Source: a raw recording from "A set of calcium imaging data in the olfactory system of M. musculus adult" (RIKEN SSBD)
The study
In vivo two-photon GCaMP imaging of the adult mouse olfactory system, comparing activity during nasal airflow and during odors at several dilutions. This is one recording of many, not chosen for what it shows, and may be uneventful.

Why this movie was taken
It is an odor trial, amyl acetate 1:2000 (name and dilution inferred from the file label); the same series includes increased-airflow trials. The strip is from olfactory bulb glomeruli; the signal is inferred to be mitral/tufted cell dendrites. GCaMP variant and genotype are not given. Artificial sniffing, one cycle per 0.6 s (inferred). Stimulus times are not recorded; onset near 43 s is inferred from sampled trials of the series, and the end is unknown. Both panels show the same 505 x 24 µm strip, 0.66 µm per pixel. Top: gray fluorescence, fixed contrast, lightly smoothed. Bottom: dF/F against the mean of 36-41 s, blurred 4 µm: black no change, red +30%, yellow +80%, white +150% or more, blue -25%, cyan -50%. Detector offset was not subtracted. 253 frames, 0.111 s apart, each the mean of 3 scans, covering 36.0-63.9 s of a 70 s recording. No motion or bleaching correction, so movement can mimic signal.

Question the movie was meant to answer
Does fluorescence change around the inferred odor time, and if so where, in which direction and for how long?

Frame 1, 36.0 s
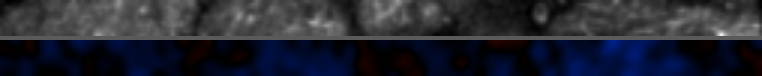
The strip crosses several olfactory bulb glomeruli, the neuropil balls where sensory axons that generally share one odorant receptor contact the apical dendritic tufts of mitral and tufted cells. Four textured domains, probably separate glomeruli, are divided by dim gaps where periglomerular cells, glia and vessels would normally lie. A dimmer sliver at the outer edge of the first domain, and the wide dim stretch between the third and the last, may be further glomeruli that are mostly out of focus or weakly labelled. A small oval beside the last domain, brightest along one rim, is probably a cell body.

Air drawn over the nasal epithelium excites sensory neurons through odor binding and, in some, through airflow itself. Their glutamate depolarizes the tufts, and calcium entering through receptors and voltage-gated channels brightens GCaMP. Periglomerular and short-axon cells oppose this by inhibiting both sensory terminals and tufts, so an odor can raise calcium in some glomeruli and lower it in others. The trial asks which effect dilute amyl acetate has here, on top of artificial sniffing.

The tufts are now in their pre-odor state, about 7 s before the inferred onset. Calcium signal in the last glomerulus, and more weakly in the first two, sits modestly below its own 36-41 s average, while the third is near it. This could be a trough in sniff-locked or spontaneous activity, though one frame cannot show a rhythm or exclude a slight focus change.

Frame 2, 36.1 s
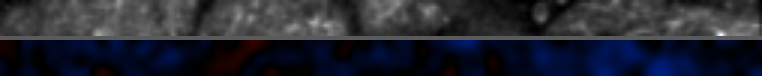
The tufts remain in their pre-odor state, with no clear calcium event across this 0.11 s, less than a fifth of one artificial sniff. The last glomerulus still sits about 5% below its own average. Its dip has now lasted two frames, so frame-to-frame noise is less likely, and a low point in sniff-linked or spontaneous input is the simplest reading. The tissue has not visibly slid along the strip, so sideways movement is an unlikely cause, though a small focus change is not excluded. A GCaMP trough should outlast one frame, because even fast variants decay over about 150 ms in cortical neurons [PMC7378796].

The second glomerulus drifts back toward its average while the third slips slightly below, changes too small and patchy to count as responses. A faint rise along the border between the first and second glomeruli is equally small and is probably noise. These fluctuations give a first idea of the variability an odor response must exceed.

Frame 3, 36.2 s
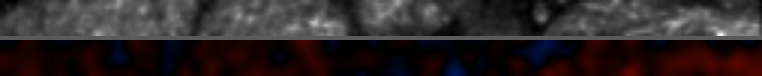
The tufts of the last glomerulus swing from about 5% below their average to about 5% above it within one frame, and the first two glomeruli rise weakly with them. The third stays mixed. No odor is expected for nearly 7 s, so the likeliest neural cause is sniff-driven input: airflow can excite sensory neurons mechanically, and their glutamate would depolarize tufts in several glomeruli at once. GCaMP can begin to rise this quickly, whereas its fall is usually slower.

A sideways tissue shift should pair gains with losses along edges. The rise instead spreads through the interior of the last glomerulus, and the tissue pattern stays in register along the strip. The small cell body beside it was already slightly low in the two frames before, so its dimness is not a sign of movement now. A small change in focal depth could still brighten the glomerulus broadly. A sniff-linked signal should recur about every 0.6 s; one swing cannot show that, and this remains baseline variability.

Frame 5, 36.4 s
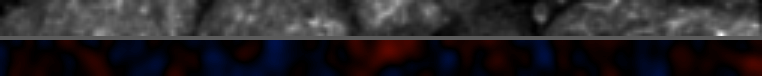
The tufts of different glomeruli rise and fall at slightly different times, as expected if sensory volleys reach them at different points of the sniff, still well before the expected odor. The last glomerulus stays about 7% above its average for one more frame, then falls back to a patchy mixture near baseline within about 0.11 s, while much of the second slips below its own average. This fall is brisk but does not rule out calcium: the indicator here is unknown, and fast variants decay over about 150 ms in cortical neurons [PMC7378796].

The left part of the third glomerulus rises one frame after the last one, reaches about 8%, and is still raised in the next frame while the last is fading. A single tissue movement would be expected to change neighboring glomeruli together, and the tissue stays in register along the strip, so staggered sensory input is the better reading. A small focus change cannot be excluded. These changes set the baseline variability; whether they follow the 0.6 s sniff cycle needs more cycles.

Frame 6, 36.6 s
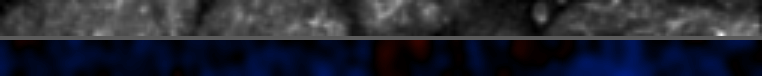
The tufts of the first, second and last glomeruli now fall together to about 3-5% below their own averages, most strongly in the last glomerulus on the side facing the small cell body. The third, which rose later, is only now returning to its average and keeps a small raised patch, so a uniform loss of excitation light or detector signal is unlikely.

This resembles the pattern at 36.0 s, when the same three glomeruli were low and the third was near average. The gap is close to one 0.6 s sniff, so the dip is probably a recurring trough between airflow-driven volleys of sensory input, but one repeat is not a rhythm.

The last glomerulus takes at least two frames, about 0.22 s, to sink from 7% above to 5% below its average, a fall that a fast GCaMP could follow. The tissue does not slide along the strip, which makes sideways movement from breathing or pulse a weak alternative; a change in focal depth is harder to exclude. Any odor-evoked suppression would have to outlast these brief dips.

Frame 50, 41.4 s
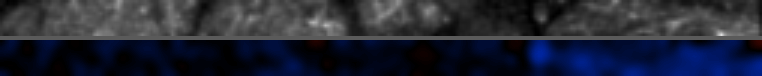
The glomeruli are still in their pre-odor state, and their tufts are rhythmically driven. Across this interval calcium in all four rises and falls every 0.6 s, one cycle per artificial sniff, swinging about 7% either side of the mean in the last glomerulus and 3-6% in the others. In the cycle ending here, signal climbs from a trough at 40.9 s to a modest peak near 41.1 s, then sinks to another trough at 41.4 s.

Each glomerulus keeps its own phase: the second peaks about 80 ms before the last in every cycle, the first nearly with it, and the left part of the third about 65 ms after it. The timing steps at the glomerular borders, as expected if each receives its sensory volley at its own point in the sniff, and one shared movement or focus shift would not produce it. Sniff-locked calcium signals without odor are known in mouse tufted and mitral cells [PMC7378796].

The last glomerulus ends in a trough no deeper than those of many earlier cycles, so its tufts are not steadily suppressed. The small cell body follows a slower course, rising about 10% above its average by 37.1 s and then sinking gradually to about 12% below. Slow calcium change or slight focus drift could do this.

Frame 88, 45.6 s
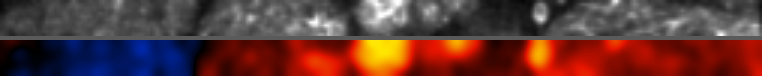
An odor response has begun, and its sign, timing and duration differ between glomeruli. The last glomerulus rises first, reaching about 20% above baseline in one frame at 43.4 s, then follows the sniff on a raised level with peaks of 55-65%. The second starts about 0.2 s later and responds most strongly, averaging nearly 90% at 44.0 s, but it falls below 20% by 44.9 s. The dim neuropil between the third and last glomeruli flares with it, to about 65%, so weakly visible tufts lie there too, while the sliver beside the first rises about 20%. The left part of the third climbs more slowly, to about 80-90% at 45.3 s, and its right part peaks near 45%, so these may be two glomeruli. The tissue stays in register, so movement cannot explain this.

The first glomerulus does the opposite. Its next sniff peak fails near 43.5 s, and calcium settles within about 0.2 s at 7-9% below baseline with its sniff rhythm nearly flat. So abrupt a drop is not bleaching. Short-axon and periglomerular inhibition, or loss of airflow-driven input, could cause it; inhibited responses are thought to arise mostly within the glomerular network [PMC3578271].

The small cell body brightens late and smoothly, passing 20% near 45.0 s and nearly 60% at 45.6 s, across several sniffs. Slow somatic calcium is plausible, but its type is unknown.

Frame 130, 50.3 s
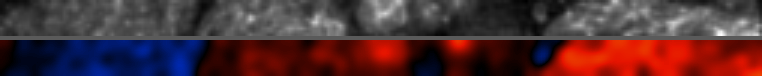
The odor-responsive tufts are still engaged about 7 s after the inferred onset, but their responses have diverged. The left part of the third glomerulus decays steadily, from roughly 65% above baseline to about 20% by 50.3 s, and is still falling, so its response was partly transient; the right part is back at baseline. Sensory-neuron adaptation or growing inhibition of sensory terminals could do this, as could falling odor concentration. The second glomerulus holds near 15%, with three larger volleys of 30-35% at successive sniffs between 48.2 and 49.4 s.

The last glomerulus follows every sniff on a level that has eased from about 35% to 24%. In the latest cycle calcium sinks to about 9% at 49.8 s, climbs to nearly 40% by 50.1 s, then begins to decay. Fast rise and slower fall fit a volley of sensory input.

The first glomerulus stays 8-10% below baseline, hardly deeper than at 45.6 s, and its sniff rhythm remains nearly flat. A steady plateau fits sustained inhibition or reduced tonic input.

The small cell body peaks near 70% at 46.2 s and fades smoothly to baseline by about 50 s, without following individual sniffs. Its time course differs from every glomerulus, so it cannot be assigned to the last one.

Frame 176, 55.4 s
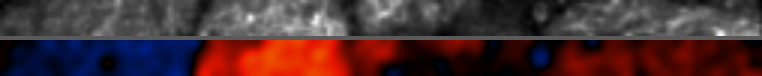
The odor response is now uneven about 12 s after the inferred onset: one part has faded while sniff-locked drive persists elsewhere. The left part of the third glomerulus has dropped from about 20% to near 5% by 53 s, with only small sniff ripples, so its response was transient. Adaptation, inhibition of its sensory terminals or falling odor could each explain this, but the last glomerulus keeps swinging from about 5-10% to 35% at every sniff through 54.9 s, which argues against a general loss of drive until then.

The second glomerulus peaks at 13-24% in most sniffs, about 0.12 s before the last in each one. Its lead is therefore stable, in the same order as before odor, and one shared focus shift fits poorly. At 55.4 s it makes a larger volley, climbing from about 15% to more than 30%, its biggest since 49.4 s. The last glomerulus has fallen almost to baseline by 55.3 s and has recovered only to about 10%, so the two may be starting to part.

The first glomerulus stays 8-10% below baseline with almost no sniff rhythm, still consistent with sustained inhibition or reduced tonic input. The small cell body has sunk slightly below baseline and stays there, so it again does not follow the last glomerulus.

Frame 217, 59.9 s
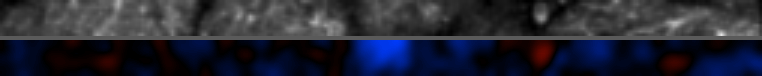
The odor response ends early in this interval, probably because the odor stopped near 55 s. The last glomerulus's volley at 55.5 s reaches only 14%, calcium is below baseline by 55.7 s and averages about 6% low until 57.5 s, then its modest pre-odor rhythm recovers by about 59 s. The second gives shrinking volleys until about 56.6 s and then returns to baseline.

The first glomerulus begins to recover at 56.0 s, within a sniff of the last one's failure, and both its mean level and its sniff rhythm are back to normal by about 58 s. Bleaching would not reverse, so the earlier drop was more likely odor-linked inhibition or reduced airflow-driven input, now released.

The left part of the third glomerulus, earlier a strong and long-lasting responder, keeps falling instead. It crosses baseline near 56.4 s and sinks gradually to about 15% below, deeper at its center, with little sniff rhythm left. Adapted sensory neurons or lingering inhibition could be cutting its tonic airflow drive.

The small cell body brightens a second time, starting near 56.3 s, holding about 35-45% above baseline from 57.0 to 58.9 s and fading by 59.9 s. Its center and rim brighten together without displacement, so slow somatic calcium after odor offset is more likely than a focus shift. Neurons around glomeruli can respond to odor offset [PMC3578271], though this one also rose after onset.

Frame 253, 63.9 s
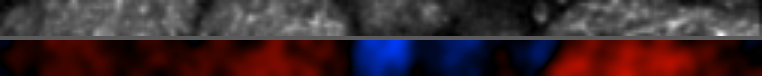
The tufts are in a sniff-locked rhythm without the sustained odor response. In the last glomerulus, calcium sinks from about 12% above baseline at 63.3 s to about 6% below it at 63.7 s, then climbs back by 63.9 s. A fall slower than the rise fits airflow-driven sensory volleys and GCaMP decay. The first glomerulus follows more weakly and almost in step. The second again peaks roughly 0.1 s ahead of the last in every cycle of this interval, as it did before odor, so its lead is a stable property of its drive. The first's participation supports its release from odor-linked inhibition, or the return of its sensory input.

The left part of the third glomerulus remains about 15-16% below baseline, hardly changed in 4 s, and its sniff rhythm is only about a fifth of its pre-odor size. Loss of the rhythm as well as the mean favors weakened airflow-driven input over a brief focus shift, probably from sensory adaptation or lingering inhibition, though slow drift or local bleaching remains possible.

The small cell body fades to baseline by about 61 s and then sits slightly below it, so its brightening was temporary, with its cause still unresolved.

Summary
Mitral and tufted tufts receive glutamate from odor- and airflow-sensitive sensory neurons, while periglomerular and short-axon cells restrain both. Before odor, calcium in every glomerulus fluctuated modestly at 0.6 s per cycle, each at its own phase. The timing stepped at glomerular borders and the tissue did not slide along the strip, so sniff-driven input explains this better than movement.

The last glomerulus rose at about 43.4 s, peaked near 65% around 44 s, and then rose and fell with every sniff on a raised, slowly declining level. The second rose about 0.2 s later to nearly 90% at 44.0 s, dropped below 20% within a second, and stayed modestly raised. Dim neuropil between the third and last flared with it. The left part of the third climbed to about 80-90% at 45.3 s and faded to near 5% by 53 s. The first fell 7-9% at 43.3 s and lost most of its sniff rhythm.

The last large volley in the last glomerulus came near 55 s and it was below baseline by 55.7 s. The first began to recover at 56.0 s. The left part of the third kept falling, to about 15% below baseline, and stayed there. A small cell body brightened slowly twice, peaking at 46.2 s and 57.7 s.

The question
Yes, fluorescence changes around the inferred odor time, in both directions. The last glomerulus is raised from about 43.4 to 55.6 s, roughly 12 s. The second has a large transient of about 1 s and then a modest rise until about 56.6 s. The left part of the third rises from 43.5 s and decays over about 9 s. The first is low from 43.3 to about 56 s.

The movie answers direction, place and duration clearly. It does not by itself prove that amyl acetate was the cause, because valve times and an unchanged-airflow control are missing. However, in an increased-airflow trial of the same tissue, the first glomerulus rises and the last falls, the reverse of the pattern here. An accidental airflow increase therefore cannot explain this response. Detector offset was not subtracted, so true fractional changes may be larger than these percentages.

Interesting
First, the left part of the third glomerulus responds strongly, fades during odor, and then sits about 15% low with its airflow rhythm cut to about a fifth. It also dips after the increased-airflow trial, so the after-effect probably follows strong drive in general and is not specific to odor. Sensory adaptation fits, since reduced glomerular responses after a 30 s odor were traced to the periphery [PMC4585128], but lingering presynaptic inhibition is possible. Repeated trials with focus tracking, sensory-terminal imaging and GABA-B blockade would help separate these.

Second, airflow and odor act in opposite directions on the first and last glomeruli. The first is suppressed within about 0.2 s of its neighbors' activation and recovers within a sniff of their release, so bleaching is excluded. Lateral inhibition or lost airflow-driven input could explain it. Imaging its sensory terminals and silencing short-axon cells would test both.

Third, the second glomerulus leads the last in every measured cycle, by about 80-95 ms before and after odor and about 115 ms during it. I am confident in the order and less sure that the lead lengthens, because frames are 111 ms apart. Faster imaging aligned to recorded airflow would settle it.

Fourth, the cell body's slow rises follow both onset and offset and ignore single sniffs. Neurons around glomeruli can signal onset or offset [PMC3578271], but a glial cell or slow focus change remains possible. Only one trial shows both rises, and repeats would test them.

